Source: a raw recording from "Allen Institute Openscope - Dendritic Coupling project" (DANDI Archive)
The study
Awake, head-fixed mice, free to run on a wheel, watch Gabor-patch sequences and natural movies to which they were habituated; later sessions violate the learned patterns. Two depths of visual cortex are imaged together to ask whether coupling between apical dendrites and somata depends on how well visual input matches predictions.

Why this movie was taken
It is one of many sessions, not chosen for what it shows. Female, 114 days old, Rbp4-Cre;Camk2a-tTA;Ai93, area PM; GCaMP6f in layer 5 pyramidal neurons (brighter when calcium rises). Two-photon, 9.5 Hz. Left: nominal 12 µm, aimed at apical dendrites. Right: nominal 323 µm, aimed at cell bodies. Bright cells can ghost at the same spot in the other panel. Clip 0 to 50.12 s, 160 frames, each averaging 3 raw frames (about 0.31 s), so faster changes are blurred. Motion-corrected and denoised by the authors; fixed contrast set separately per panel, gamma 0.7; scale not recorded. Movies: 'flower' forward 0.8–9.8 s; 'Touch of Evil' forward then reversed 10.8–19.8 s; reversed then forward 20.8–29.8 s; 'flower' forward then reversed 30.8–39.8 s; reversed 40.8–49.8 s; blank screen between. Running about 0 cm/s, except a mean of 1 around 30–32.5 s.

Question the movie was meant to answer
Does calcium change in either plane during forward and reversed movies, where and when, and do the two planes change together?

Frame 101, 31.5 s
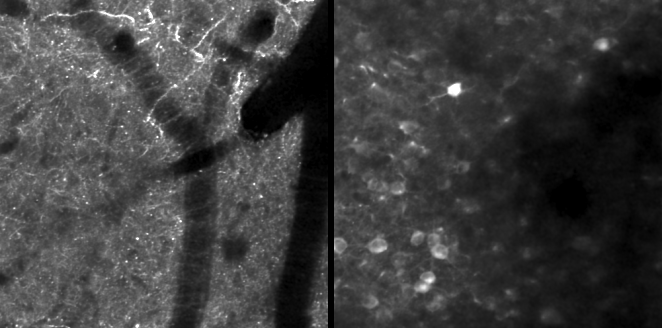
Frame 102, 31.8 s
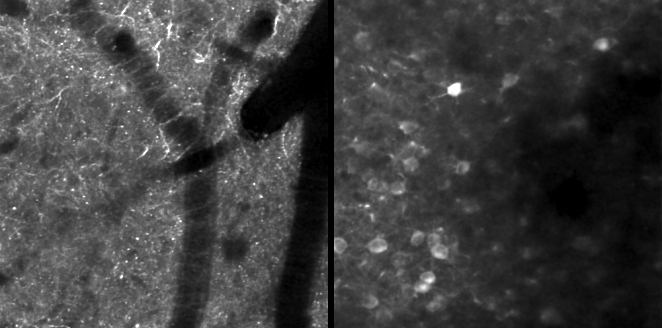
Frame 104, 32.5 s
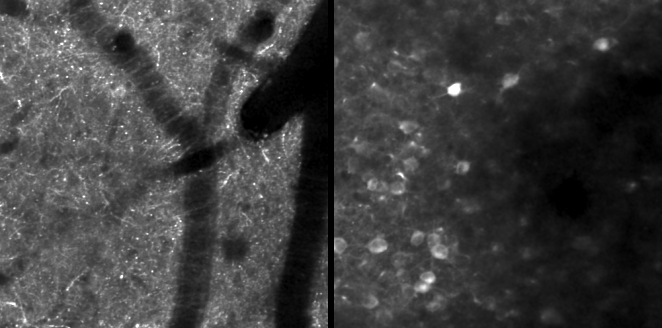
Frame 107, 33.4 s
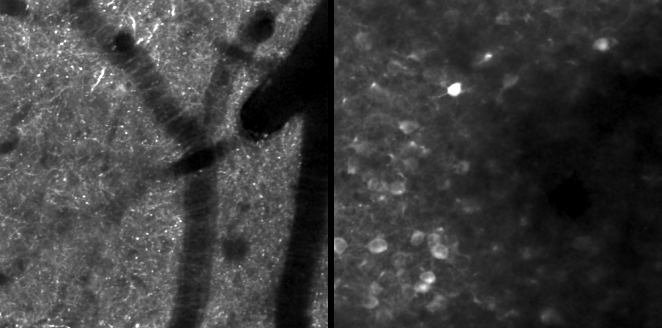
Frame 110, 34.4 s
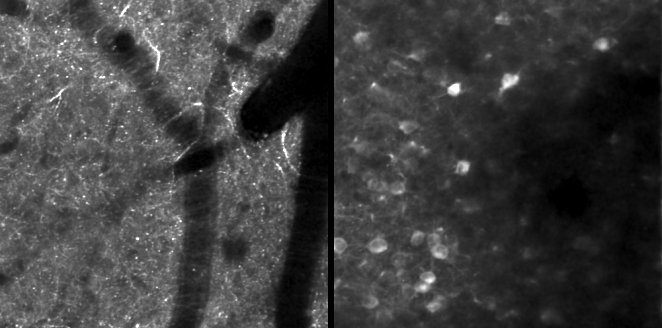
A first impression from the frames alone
A whole tuft web fires twice with the same deep process and not with the saturating soma nearby. Frames: the web and the slanting process rise together at 31.2-31.5 s and again at 44.8-45.1 s. The upper soma that saturates at 31.5 s is silent the second time. Known: an apical calcium spike or back-propagating spikes can fill a tuft and its trunk together. Inference: the web is probably the tuft of one deeper neuron whose tilted trunk crosses the deep plane, so timing across planes could assign tufts to parents. Two repeats cannot exclude two cells sharing input.

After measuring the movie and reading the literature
Surface branches and a deep process fire together
In a mouse's visual cortex, one web of branches near the brain surface brightened six times in two recordings made two days apart, and all six times one small slanting process about 0.3 mm deeper brightened with it, as expected if both belong to one neuron.

A layer 5 pyramidal neuron sends a trunk to the surface, where it fans out into a tuft. The two panels sample both depths at once, so a tuft and its own trunk should light together repeatedly while neighbours come and go.

The missing test comes first: nobody has traced this cell between the planes, and its soma is not seen. What follows rests on timing and shape.

A web of branches around the upper pial vessels flares at 31.5 s and 45.1 s. Both flares trace the same branches, 862 shared pixels against about 21 by chance. In the deep plane a small slanting spot peaks in the same two frames, r=0.97. The upper soma that saturates at the first flare stays at baseline in the second.

Two coincidences prove little: in this clip 25 of 74 deep spots find superficial pixels matching above r 0.85. I therefore fixed such pairs in the main movie and retested them two days earlier. Most fell apart. This pair was the best of the 74, r=0.96, and 2 of the 25 stayed above 0.8. In all, 6 of 6 web events have the process and 6 of 6 process events have the web, including one weak one.

Measurements against it: on the earlier day only 10-13 of 14 branch pieces passed threshold, so "whole web" is strictly true of the main clip. In a clip 22 days earlier and 10-13 um deeper, the process's site brightens two or three times without the web. There the web's branches never show, even in a maximum projection, so they are probably out of plane; the clip neither supports nor refutes the pairing.

The data handling is unlikely to make this. Averaging three frames blurs timing to 0.31 s and hides order, but does not create coincidences in separately processed planes. Motion is at most 0.1 px, and the web ghosts at about 1% of its display signal, away from the process.

The process is 9-10 by 6 px with a constant tilt, about half a soma's area or less, so I infer an oblique trunk. Whether apical spikes or back-propagating bursts drive it is untested; lags are inconsistent.

In kind this is known: Francioni and colleagues showed tuft-wide transients highly coupled to trunk and soma in sparsely labelled V1 cells (PMC6974354). Earlier OpenScope work did not record somata and dendrites of the same cells (PMC10860604); I found no paper on this dataset. What is new is one plausible pair, in densely labelled PM, found again on another day.

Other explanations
Two neurons with shared input: about 0.09. For: dense labelling, and 25 of 74 deep spots find superficial pixels with r above 0.85 in the main clip alone, so one clip proves little; three process events lack the web in the third clip. Against: those chance matches mostly fail two days later, while this pair does not; nearby active somata part company (upper soma r 0.21 and -0.04; second soma 0.18 and 0.12).
Ghosting between panels: about 0.02. For: a faint ghost of the web does exist. Against: about 1% of display signal, and the process lies off the web with no excess in the superficial plane there.
Global arousal or running: about 0.01. For: the frame-101 event falls in a widespread rise with slight running (record). Against: the other five events occur at recorded speed 0, and other cells do not follow.
Motion, focus, averaging or denoising: about 0.01. Shifts at most 0.1 px; planes come from separate files.
Within the one-neuron reading, an out-of-focus soma instead of a trunk: about 0.1; against it are the small area and elongation.

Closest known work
Nearest: PMC6974354 (opened, passages), Francioni 2019. Layer 5 soma, trunk and tuft in awake V1, two planes on average 170 um apart, imaged semi-simultaneously in sparsely labelled, reconstructed cells; tuft transients are widespread and highly correlated with the trunk. Same: tuft events matched deeper in the cell. Differs: here PM, dense Rbp4 labelling, nominally about 310 um apart, identity inferred from timing and found again two days apart. What is left as new is that one pair.
PMC10860604 (opened, passages): same research line, but not the same neurons; cites Beaulieu-Laroche 2019 for strong coupling (not found in the searches, not opened).
PMC10192216 (opened, one passage): a correlation criterion for merging ROIs, not for pairing planes.
PMC13537764 and PMC13174336 (abstract openings only): frontal layer 5 tuft and somata over learning; a different question.

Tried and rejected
A ghost of the web as source of the process (rejected). The saturating soma as parent (rejected). The soma at x=129, y=166 as parent: active at frame 144, silent at 101 (rejected). Tuft leading trunk: lags inconsistent and below frame time. A whole-main-clip match as proof: 25 of 74 spots pass r 0.85, so not diagnostic alone. rec_15985715 as a negative control: the web is not visible in it, so uninformative. Lock to a movie moment (main 31.5 and 45.1 s; earlier day about 4.7, 27.4, 41.9, 46.9 s): no obvious repeat, not formally tested.

